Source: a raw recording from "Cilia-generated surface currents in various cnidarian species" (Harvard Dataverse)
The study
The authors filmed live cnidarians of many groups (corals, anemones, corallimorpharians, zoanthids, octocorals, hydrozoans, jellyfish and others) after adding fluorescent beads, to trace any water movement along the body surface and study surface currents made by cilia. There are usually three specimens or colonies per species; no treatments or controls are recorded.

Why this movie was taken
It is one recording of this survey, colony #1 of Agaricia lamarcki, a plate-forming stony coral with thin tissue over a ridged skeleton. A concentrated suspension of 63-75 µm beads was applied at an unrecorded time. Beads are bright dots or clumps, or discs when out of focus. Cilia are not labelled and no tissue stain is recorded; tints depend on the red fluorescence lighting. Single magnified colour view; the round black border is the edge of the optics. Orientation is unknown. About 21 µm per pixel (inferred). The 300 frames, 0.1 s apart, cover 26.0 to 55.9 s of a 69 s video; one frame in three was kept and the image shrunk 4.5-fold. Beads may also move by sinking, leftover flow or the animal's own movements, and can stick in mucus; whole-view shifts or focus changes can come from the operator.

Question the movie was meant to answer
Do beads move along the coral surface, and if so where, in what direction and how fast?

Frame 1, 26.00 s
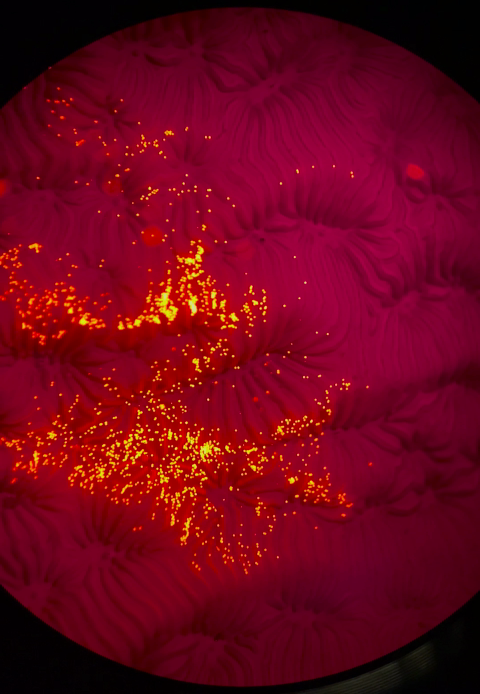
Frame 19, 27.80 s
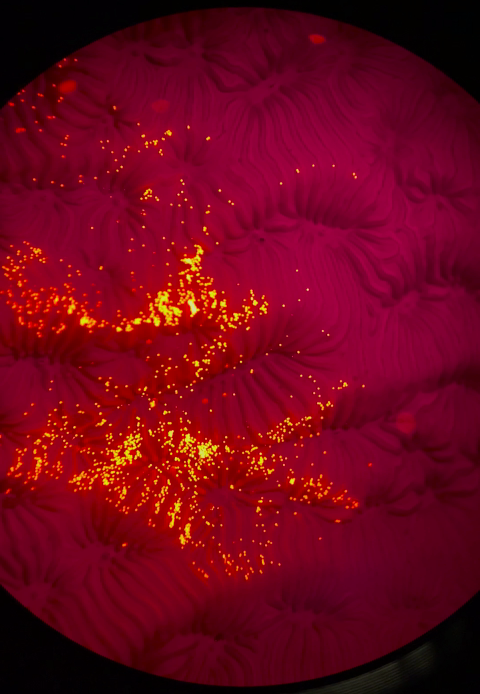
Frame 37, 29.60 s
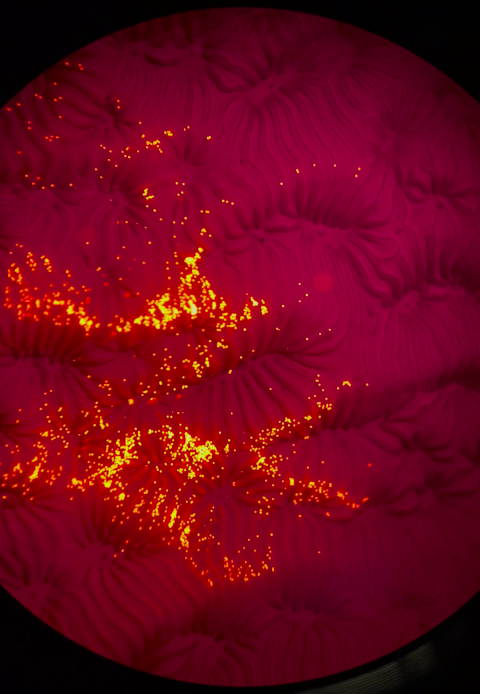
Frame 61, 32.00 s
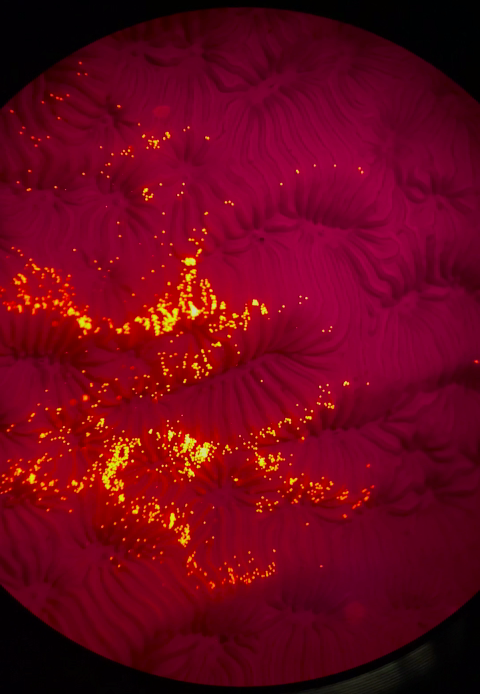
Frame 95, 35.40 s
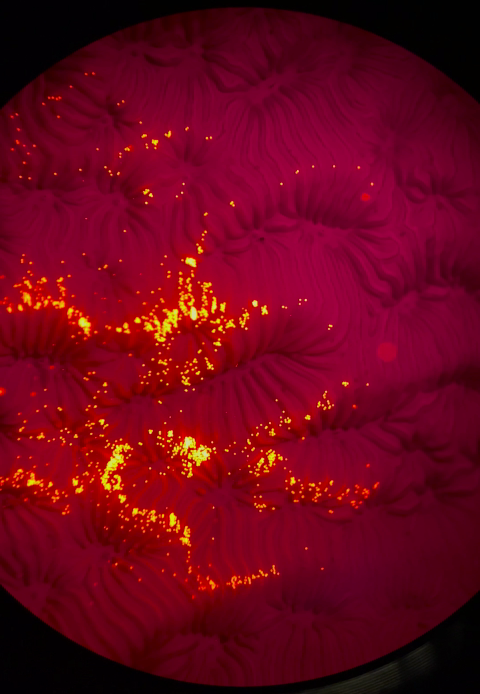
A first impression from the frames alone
Polyps clear their own discs and beads stack up as lines between calyces, as if each polyp holds a territory. Seen: between 26.0 and 32.0 s the disc around the middle calyx empties. Broad bead fields narrow to an arc, a lower band and an outer line, which become compact lines or clumps by 35-39 s. The notes report stragglers at about 0.15 mm/s behind a front at about 0.05 mm/s, and strays near the neighbouring calyx that turn back out by 35.4 s. Inference: outward surface flows of adjoining polyps meet and cancel. Cilia were not seen, and skeletal relief or mucus could also stop beads. It matters because a continuous tissue sheet would then be partitioned hydrodynamically into polyp-sized cells.

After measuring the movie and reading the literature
Coral sweeps beads into lines, not polyp territories
On a living plate coral, about half of the polyps examined sweep beads away from their mouths and the beads gather in lines, but flow meeting from both sides was found at only a few places, no more often than at random places, so the idea that each polyp holds its own territory is not shown.

The beads are sorted on the coral surface, but the claim that each polyp holds a territory is not shown. The tests that could decide it, arrested cilia, a relief map and beads seeded on both sides, are not available, and the one general flow test possible here came out against it.

Seen: around the two middle calyces, beads within 0.59 mm fall from 20 to 2 and 48 to 27 in six seconds. Of calyces with at least ten beads, 9 of 17 in two colonies lost half or more by frame 96. Detections in the whole seeded area fell by about a third, so part of this is merging or leaving. In the first six seconds 16 of 30 calyces had mainly outward motion and 7 mainly inward; (193,330) gained beads. Inner-area outward flow exceeds shifted-calyx controls by about 2 standard deviations here and nearly 4 in colony #2. Beads move at about 0.1 mm/s into narrow lines. A few strays past the outer line return, at 39-53 s, later than the first reader wrote. The tissue is still.

Do flows from adjoining polyps meet and cancel at the lines? At two hand-picked lines in colony #2 flow arrives from both sides at 0.06-0.10 mm/s, and more weakly at one main-movie row. But these were picked by eye. An automatic scan of line sites found opposed flow at 6 of 55 and 5 of 83 testable sites, no more than random sites in the same area. Same-direction flow was much commoner. Beads also leak past the lower band. Closed bead loops exist but are not concentrated at lines. Placement relative to calyces was significant in one colony for each measure and not in the other.

High beads drift in another direction, so the visible overlying current does not explain the first 24 s. Cilia are the likely motor, by inference. What stops the beads is open: slowing over septal margins, relief, mucus and local opposed flow may all act. After about frame 250 a common drift moves the outer line; its cause is unknown. Top-down projection hides vertical flow, and the excerpt starts after beads were added.

The nearest paper opened, PMC13111671, already says colonial corals partition their surface into territories connecting groups of polyps, citing Bouderlique et al. 2022, which included Agaricia and which I could not open. What remains here is a measured example in A. lamarcki, two colonies, with its limits.

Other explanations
1) Skeletal ridges or slowing over relief decide where beads stop (0.3; more likely to share in the effect). For: lines run along septal margins, outer and row lines above steep dark slopes (by eye); flow mostly passes in one direction at line sites. Against: beads that cross and return at the outer line, and opposed flow at a few sites. No relief map.
2) Mucus trapping as main cause of retention (0.05; likely contributes). For: clump (190,450) stays when other beads drift. Against: returning tracks. Not tested directly.
3) Leftover or ambient flow as main cause (0.03 for the first 24 s). Against: high beads move in another direction; calyx-related outward flow. It may act later: from about frame 250 a common right-and-up drift appears (74% of bins vx>0; correlation with the starting flow 0.10). It is not simple ciliary reversal (46% of bins reversed), and the high beads do not explain it; cause unknown.
4) Sinking (0.02): depth not measured; beads return and move in directed streams.
5) Camera movement or focus: excluded as cause by registration and a static bead row. Top-down projection could make vertical rolls look like stopping or turning in the plane; averaging to frame 135 mixes moving and retained beads; the excerpt starts after bead addition, so the first sorting is missed.

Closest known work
PMC13111671 (opened) is nearest: same dataset and method, and it states group-of-polyps territories in colonial corals. Left as new: only the measured bead lines, front speeds and a few opposed-flow places in A. lamarcki. 
Bouderlique et al. 2022 Curr Biol (not opened, no open copy found; described in PMC13111671 with Agaricia among its genera): may already contain this. 
PMC13319206 (passages opened): black corals, counter-rotating vortices between neighbouring polyps; different group and a side-on view. 
PMC7200650 (passages opened): Porites lutea, 0.2-0.5 mm ciliary vortices that vanish with arrested cilia; nothing found about polyp borders.

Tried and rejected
One cell per polyp: bead shift to mid-calyx positions beats shifted controls here (p=0.017), not in colony #2 (p=0.24); loss near calyces beats them in colony #2 (p=0.017), not here (p=0.23); radial motion over all calyces only 52-56% and 53-61% outward in frames 1-135; calyces were marked by hand after seeing the beads. 
Opposed flow at lines in general: hand-picked lines gave 2 clear and 2 weak of 7; three did not show it: main outer and main band (onward flow past the line; 15 samples beyond the outer line) and colony #2 (240,385) (same direction). The automatic scan gave 11 of 138, no more than random. 
Rolling loops as a feature of the lines: 132 and 122 closed loops found, but 91% and 87% lay within 10 px of a line, against 85% of all moving-bead samples in both; for loops above 0.15 mm, 81% of 48 and 78% of 23, i.e. no enrichment. Small loops may be clump jitter. Claim dropped. 
Automatic floater tracking was noisy and contaminated; replaced by projections. Ciliary reversal at the end: not supported.

